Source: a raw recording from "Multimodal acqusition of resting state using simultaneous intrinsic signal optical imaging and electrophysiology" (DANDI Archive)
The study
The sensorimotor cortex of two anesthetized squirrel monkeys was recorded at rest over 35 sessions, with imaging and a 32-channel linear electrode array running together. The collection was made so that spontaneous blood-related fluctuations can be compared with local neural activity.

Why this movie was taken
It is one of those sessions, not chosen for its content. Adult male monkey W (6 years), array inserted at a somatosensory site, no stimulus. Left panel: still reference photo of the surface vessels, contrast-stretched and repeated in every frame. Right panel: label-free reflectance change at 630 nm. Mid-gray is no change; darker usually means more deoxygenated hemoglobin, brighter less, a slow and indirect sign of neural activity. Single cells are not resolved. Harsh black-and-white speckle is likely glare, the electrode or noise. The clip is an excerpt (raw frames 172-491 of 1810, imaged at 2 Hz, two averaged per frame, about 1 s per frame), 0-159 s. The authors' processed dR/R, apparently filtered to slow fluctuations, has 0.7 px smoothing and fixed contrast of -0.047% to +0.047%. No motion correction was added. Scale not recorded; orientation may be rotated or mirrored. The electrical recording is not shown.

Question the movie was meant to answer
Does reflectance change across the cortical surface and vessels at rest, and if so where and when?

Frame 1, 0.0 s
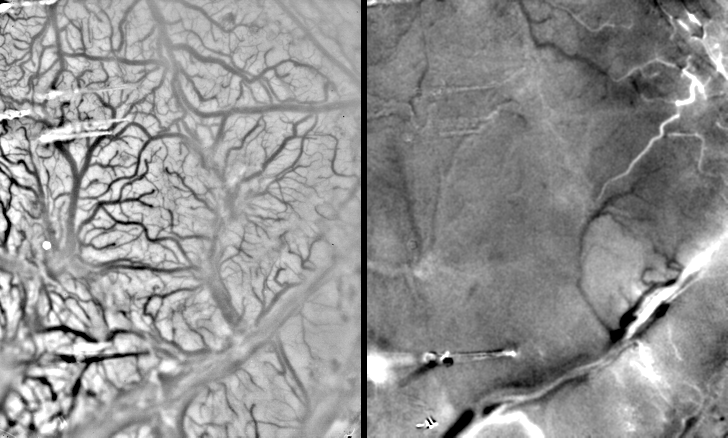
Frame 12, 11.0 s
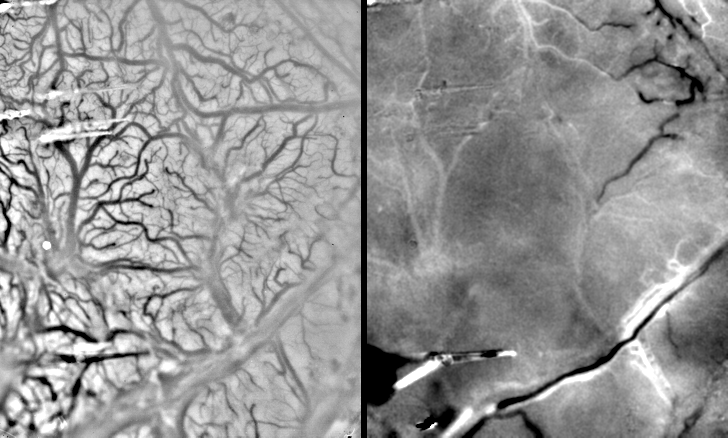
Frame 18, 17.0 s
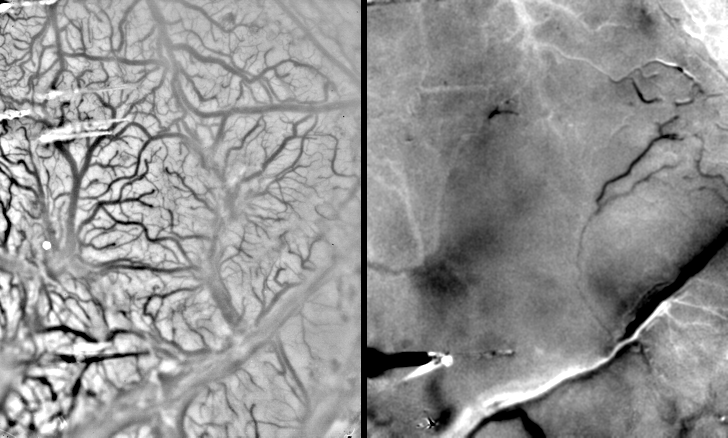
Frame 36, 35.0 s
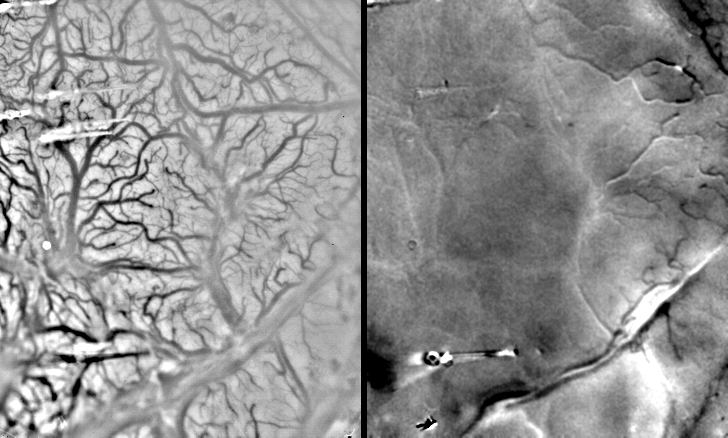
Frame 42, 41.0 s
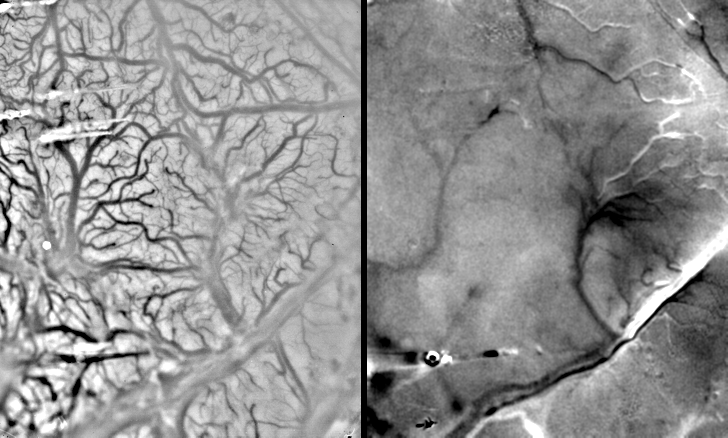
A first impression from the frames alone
The trunk's paired lanes swap polarity at the confluence, as side-by-side streams or a local pivot would produce. Seen: at 9-11 and 45 s the upper trunk is bright on the side toward the curved vessel and dark on its far edge, while below the confluence the near lane is dark and the far lane bright. At 53-59 s the upper trunk is dark, the lower near lane is bright and a thin far lane is dark. A uniform sideways shift should give both segments the same edge order, so it fits poorly. Inference: curved-vessel blood may enter the near lane and push upper-trunk blood into the far lane. At 45, 53-59, 72, 118-122 and 140-145 s the lower near lane roughly matches the curved vessel's venous or overall sign. At 11 and 17-27 s it does not. A vessel pivoting about an anchored confluence is the main alternative. The notes raised parallel streams but did not use the polarity swap as a test.

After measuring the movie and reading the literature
Vein brightness seesaws where a branch joins
In one recording of a resting, anesthetized monkey's brain, two stretches of a large surface vein on either side of a junction changed brightness in opposite directions in 10 of 11 slow swings, and the joining branch's signal was not detected farther downstream, which argues against two blood streams side by side but leaves the cause unknown.

What could not be tested comes first: there are no raw frames to track the vein's movement and no second wavelength or flow measurement, so the cause is unknown. The motion test that could be run did not establish motion.

What is seen: a large surface vein crosses one monkey's cortex and a curved vein joins it midway. In this movie the near lanes above and below the junction are opposed in 10 of 11 slow excursions, and both lanes swap in 9 of 11 (r = -0.94). None of 1,367 patch pairs at similar distances in the same movie was below -0.85. The sign flips at the junction. The dark far lane reported at 53-59 s is clear only near 58 s.

The side-by-side stream reading is not supported. With the upper trunk included, the curved vein has weight -0.04 on the lower near lane against -0.96 for the trunk. Its independent signal falls from 0.34 at the mouth to 0.03 about 12 pixels on. The raw match, r = 0.42, follows from the curved vein being opposed to the upper trunk. Some evidence leans the other way: the lower far lane weakly follows the upper trunk (0.50), although this falls from 0.73 to 0.14 between halves. Dye or flow imaging would be needed to rule streams out.

A local seesaw or tilt is my leading inference, at about even odds. The contrast is so fine that a hundredth of a pixel of movement might suffice (estimate). But the reference gradient explains under 0.5% in register and 5-7% with offsets, near chance, and one uniform displacement across both segments does no better than chance. A visible whole-field shift in another movie scored only 8-13%, so this test neither confirms nor excludes motion. Alternating blood volume is the main alternative.

Processing matters. These are filtered, averaged, clipped excerpts, and the frame mean hardly changes, as if a global signal had been removed. That can strengthen opposition, though it is unlikely to place a flip at one junction.

The complete pattern repeats in none of five other movies opened. In the two sessions of this animal where the vein is resolved, near-side opposition holds in 14 of 15 excursions (r = -0.86, a wedge wider than the vein) and 10 of 13 (r about -0.57), with lanes chosen after the fact; the far lane matches in only 9 of 15 and 6 of 13.

The nearest paper opened, PMC3172231, reports laminar oxygen gradients at retinal confluences. What is left as new is narrow: opposed time courses on either side of a junction, in one session of one animal. No paper for the dataset was found.

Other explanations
1. Side-by-side tributary streams (first reader), about 10%. For: raw r = 0.42, p = 0.04 between curved vessel and lower near lane; partial correlation 0.34 at the branch mouth; weak upper-near to lower-far link, same sign in 10 of 11 excursions, best at +2 s (0.58). Against: with the upper trunk included, the curved vessel's weight on the lower near lane is -0.04 against -0.96, within -0.11 to +0.08 at lags -4 to +6 s; its partial correlation falls to 0.03 about 12 px downstream, then -0.20 to 0.05 (null about +/-0.28 for near-mouth points). The raw match follows from the curved vessel being anticorrelated with the upper trunk (-0.48). In rec_16217876 the curved vessel correlates negatively with the lower near lane (-0.62); in rec_16217867, -0.05. The lower far lane has some independent curved-vessel weight (0.40), the wrong lane for this model.
2. Volume exchange or caliber change between segments, about 25%. For: opposition with no lag and broad signals. Against: does not by itself give opposed lanes in one segment. Untestable at one wavelength.
3. Processing or projection, about 15%. The frame mean is almost constant (sd 1.6 of 127 display units), suggesting global-signal removal, which can create opposition; filtering, averaging and clipping also help it. Against: 0 of 1,367 same-movie patch pairs are this opposed, and it follows anatomy. It could exaggerate the swap; it is unlikely to make it alone.

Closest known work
Nearest opened: PMC3172231 (passages and discussion), hyperspectral imaging of rabbit retina: oxygen gradients inside vessels, sometimes laminar, often at confluences. Same: lanes within a vessel near a junction. Different: snapshots of spectral oxygen, no temporal antiphase. It makes the stream idea known; what is left as new is only the opposed time courses above and below a junction, seen cleanly in one session.
PMC12715225 (passages opened): slow vascular oscillations in anesthetised rat cortex, with deoxyhemoglobin following draining veins. Same: slow spontaneous surface-vessel change. Different: the passages read describe no lane swap at a vein junction.
PMC5517621 (search abstract only, not opened): parallel streams at a microfluidic confluence, the principle behind the rejected reading.

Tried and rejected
Whole-field motion from fine-vessel gradients: median motion R2 0.006-0.06; no support, but insensitive because the known shift frame also scored poorly. Predicting lanes from fitted motion in the confluence patch, R2 0.5-0.6: circular, same pixels; motion fitted in the upper-trunk patch gives 0.13-0.26 for the four trunk lanes, in the lower-trunk patch 0.05-0.07 except 0.43 for the lower far lane. Far-side branch or far tissue as source of the lower far lane: r 0.31 and -0.32, not significant. A first seed in rec_16217867 fell on tissue, replaced by lane profiles. A last literature search on vein motion could not run.

